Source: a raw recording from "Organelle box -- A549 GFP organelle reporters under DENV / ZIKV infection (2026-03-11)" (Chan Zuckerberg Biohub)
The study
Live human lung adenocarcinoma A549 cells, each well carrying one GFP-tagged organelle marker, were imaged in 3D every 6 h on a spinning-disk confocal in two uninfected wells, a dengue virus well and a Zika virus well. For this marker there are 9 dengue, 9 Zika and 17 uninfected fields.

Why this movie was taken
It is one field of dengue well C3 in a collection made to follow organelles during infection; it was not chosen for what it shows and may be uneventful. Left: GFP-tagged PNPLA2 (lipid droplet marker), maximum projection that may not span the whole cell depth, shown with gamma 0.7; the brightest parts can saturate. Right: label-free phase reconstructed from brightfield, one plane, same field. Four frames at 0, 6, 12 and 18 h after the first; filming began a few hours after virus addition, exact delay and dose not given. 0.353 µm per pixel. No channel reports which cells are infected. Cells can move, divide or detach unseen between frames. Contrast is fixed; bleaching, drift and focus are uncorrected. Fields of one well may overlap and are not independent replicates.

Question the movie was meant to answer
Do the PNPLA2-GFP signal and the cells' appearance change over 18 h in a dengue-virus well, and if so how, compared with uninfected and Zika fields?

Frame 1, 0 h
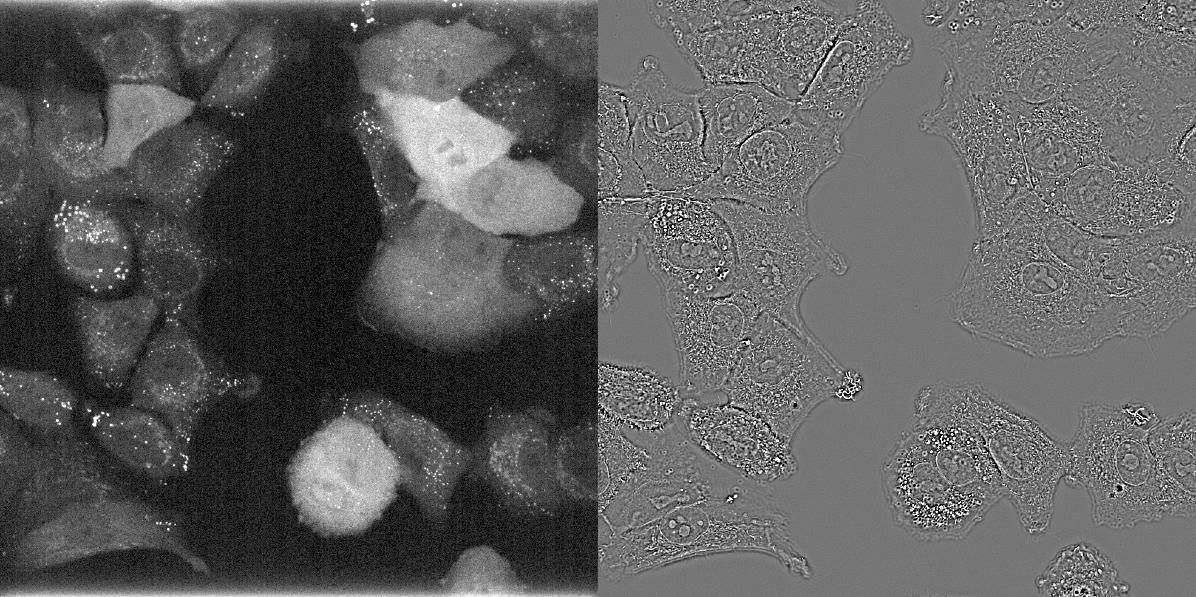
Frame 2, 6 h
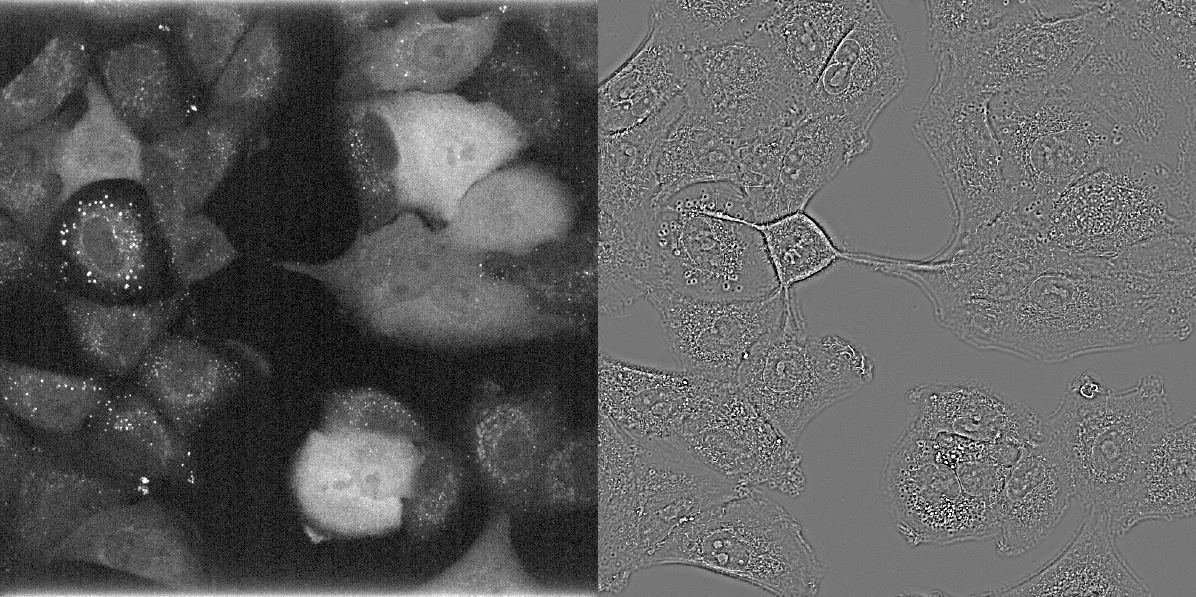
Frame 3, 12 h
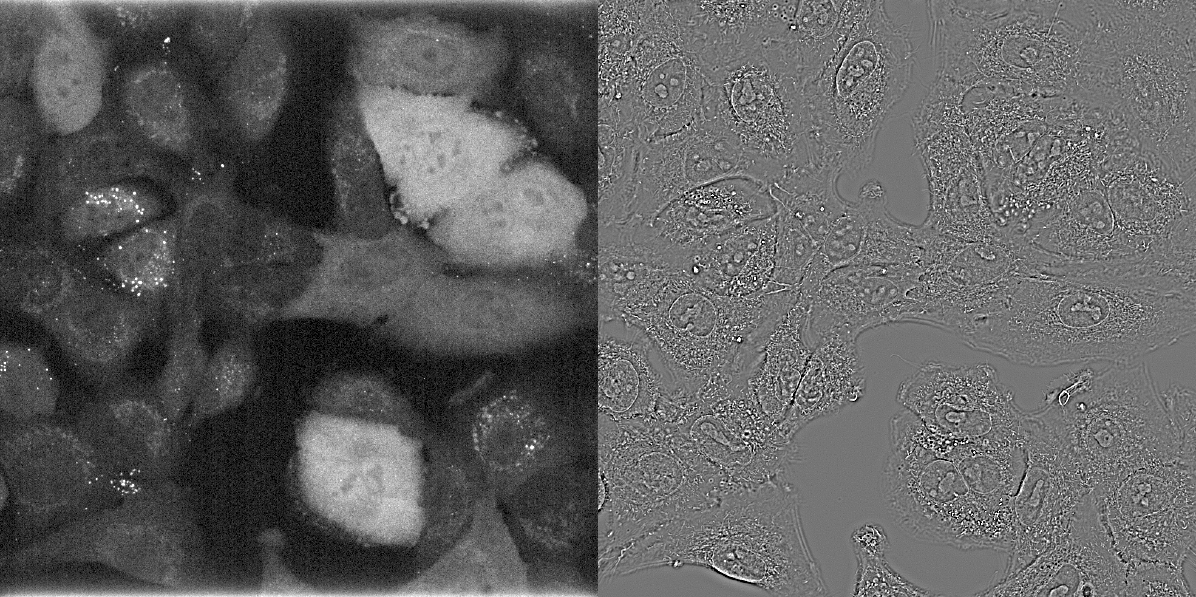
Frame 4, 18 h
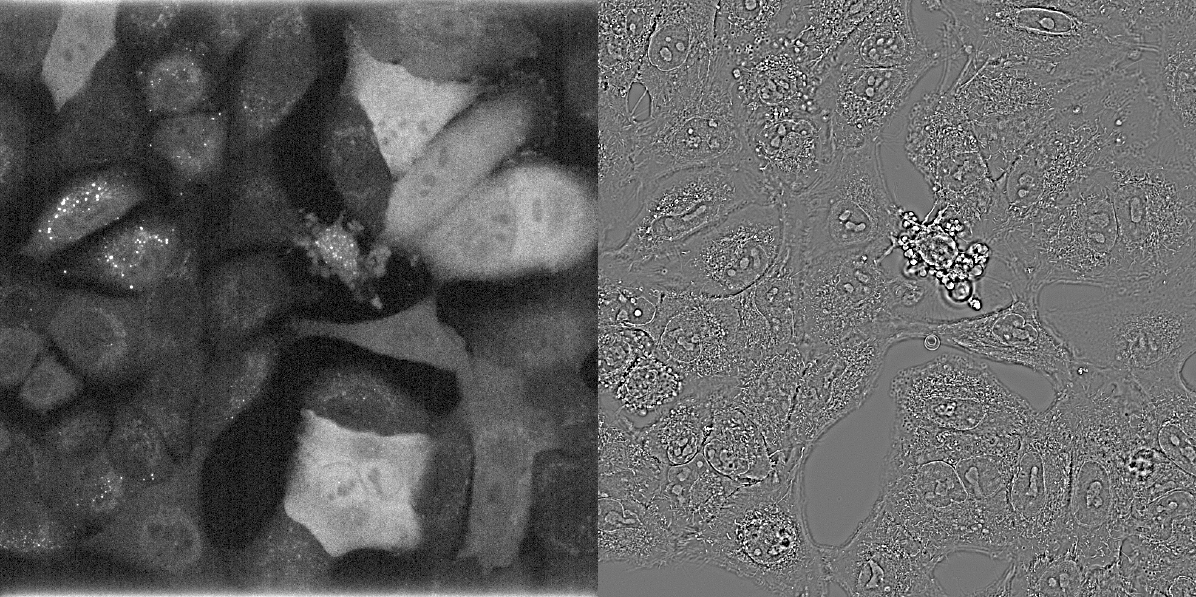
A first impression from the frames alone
PNPLA2 leaves small punctate sites across the field while the diffuse pool hardly dims. In the frames, fine PNPLA2 puncta thin at every step. My earlier counts were about 19, 11, 7 and 5 per 1000 µm² of cell area, with diffuse signal down only about 10%. In the limited comparison already made, two other fields of this well and one Zika field fell steeply, while two uninfected fields fell less. PNPLA2 marks lipase on droplets, so the change could be droplet consumption (lipolysis or lipophagy) or lipase release from droplets that persist. Dengue-driven lipophagy is known in hepatoma cells but is not shown here. There is one well per virus and infected cells are unmarked.

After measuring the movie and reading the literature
Fat-droplet lipase spots fade in virus-well fields
Over 18 hours, bright spots of a fat-droplet enzyme thinned by about 68-83% in 4 of 4 lung-cell fields from one dengue and one Zika well, but by at most about a third in 3 of 3 fields from two uninfected wells, while the enzyme's diffuse signal did not fall.

What cannot be tested comes first: there is one well per virus, infected cells are unmarked, and there is no lipid dye or z-stack. Cause and mechanism are therefore inference.

PNPLA2 (ATGL) is the lipase that starts triglyceride breakdown at lipid droplets. At 0 h most cells of this dengue-well field carry fine GFP puncta; by 18 h most are smooth, though two droplet-rich cells at left keep large puncta.

The thinning is real. With one detector for every movie, puncta fall 15.9, 10.9, 6.5, 3.4 per 1000 µm², and the absolute number from 310 to 86. The first reader's 10% dimming of the diffuse pool is not found: it rises slightly, as in uninfected fields, so bleaching does not fit.

Four of 4 virus-well fields show it (end/start 0.20, 0.31, 0.32 for dengue, 0.17 for Zika) and 0 of 3 uninfected fields show a comparable fall (0.77, 0.96, 1.23). The groups separate at three thresholds. Speaking against a clean contrast, one uninfected field drops to 0.64-0.77 depending on settings. The Zika field has collapsed by 6 h while dengue is gradual, a difference resting on one Zika field.

Could the projection have produced it? Partly. It may miss cell depth. Coarser GFP texture falls in three virus fields, and spots widen in Zika and one dengue field. Finest texture is steady and the brightest remaining dengue spots look narrower. My blur simulation depended on the noise added and settles nothing. I give focus or z-coverage about 0.15, a non-viral well effect about 0.2, and infection about 0.65.

What the loss means is open. Droplet consumption or shrinkage is simplest and fits print: dengue lowers droplets in Huh-7.5, HeLa and HepG2, by autophagy, and Zika lowers them in Huh-7. In Zika-infected Huh7 ATGL protein was unchanged, resembling the unfading GFP pool here. The alternative, lipase leaving droplets that persist, is favoured by phase granules that do not thin and late cells with GFP-poor round bodies, but uninfected cells show such bodies too, the detector is not droplet-specific, and a matched filter failed its positive control.

No paper accompanies the data and none was found. Droplet loss under both viruses is known; a live PNPLA2 time course in A549 was not found in my searches of openly licensed papers. I class it as a new case of a known kind. Deciding tests: all 35 fields with z-stacks, replicate wells, a neutral-lipid dye, viral antigen, and ATGL or autophagy inhibition.

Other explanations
1. PNPLA2 leaves droplets that persist. For: phase granules do not thin (dark granules 45 to 70 per 1000 µm² in the main field), and an 18 h cell has many phase-round bodies with few GFP puncta. Against: the granule detector is not droplet-specific (about 23% GFP-positive at the start against about 15% by chance), phase focus changes, uninfected cells also show GFP-poor round bodies. About 0.15-0.2 overall; not testable here.
2. Well effect unrelated to virus (medium, inoculum, plate row: uninfected A,B, virus C,D). For: one well per virus. Against: all fields start at 8.6-15.8 and two viruses agree. About 0.2.
3. Focus or z-coverage. For: the projection may miss depth; coarser texture falls and spots widen in some virus fields, most clearly Zika. Against: finest texture steady, brightest dengue spots not broader, perinuclear GFP detail visible late. About 0.15.
4. Bleaching: does not fit, diffuse pool unfaded. Under 0.05.
5. Dilution by growth or cell exchange: cell area rises as much in uninfected fields and absolute numbers fall in virus wells. Under 0.05 as sole cause.
6. Rising diffuse signal hiding spots: it rises in uninfected fields too, where spots are still counted. Under 0.05.

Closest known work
Nearest opened: PMC11051834 (passages): review table listing droplet decrease with dengue-2 in Huh-7.5, HeLa and HepG2 and with Zika in Huh-7.5 and HeLa, increase in other cells. Same direction; no A549 dengue or Zika entry in the passages read.
PMC7381349 (opened, passages): Zika lowers number and volume of LipidTOX droplets in fixed Huh-7 at 24 h with viral antigen staining. Same direction; other cell, stain, no time course.
PMC3185800 (opened, passages): dengue lowers droplet volume and triglycerides by autophagy. Same direction; no live PNPLA2 reporter in the passages read.
PMC9667116 (opened, passages): Zika reduces droplet size and triglyceride in Huh7; ATGL (PNPLA2) protein unchanged at 24 h, resembling the unfading GFP here; ATGL location not reported in the passages read.
PMC3966871 (opened, one passage): dengue-2 proteome of A549; cites droplet depletion by others; no PNPLA2, ATGL or perilipin passage returned.
PMC12621716 (opened, only a short text available, no match): cholesteryl-ester droplets needed by flaviviruses.
PMC7316345 (abstract only): ATGL degrades droplets for hepatitis C.
PMC9992922 (abstract only): Zika increases droplets in neuroblastoma, opposite direction.
Left as new: a live time course of PNPLA2 puncta in A549 with the total pool unfaded, in one well per virus.

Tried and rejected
Loose GFP-only mask covered empty background, replaced by phase texture. A run of the blur and phase tests returned no output, rerun as a check. Blur simulation: with modest noise it predicts lost fine texture, with more noise it does not, so it is not used. Matched filter for phase droplets failed its positive control (few hits in droplet-rich frames). Falling GFP-positivity of phase granules (0.23 to 0.07) was rejected as proof of lipase release because the start is near chance. Bleaching, dilution and overlapping fields (largest cross-correlation 0.04) were not supported. A sixth movie could not be opened.

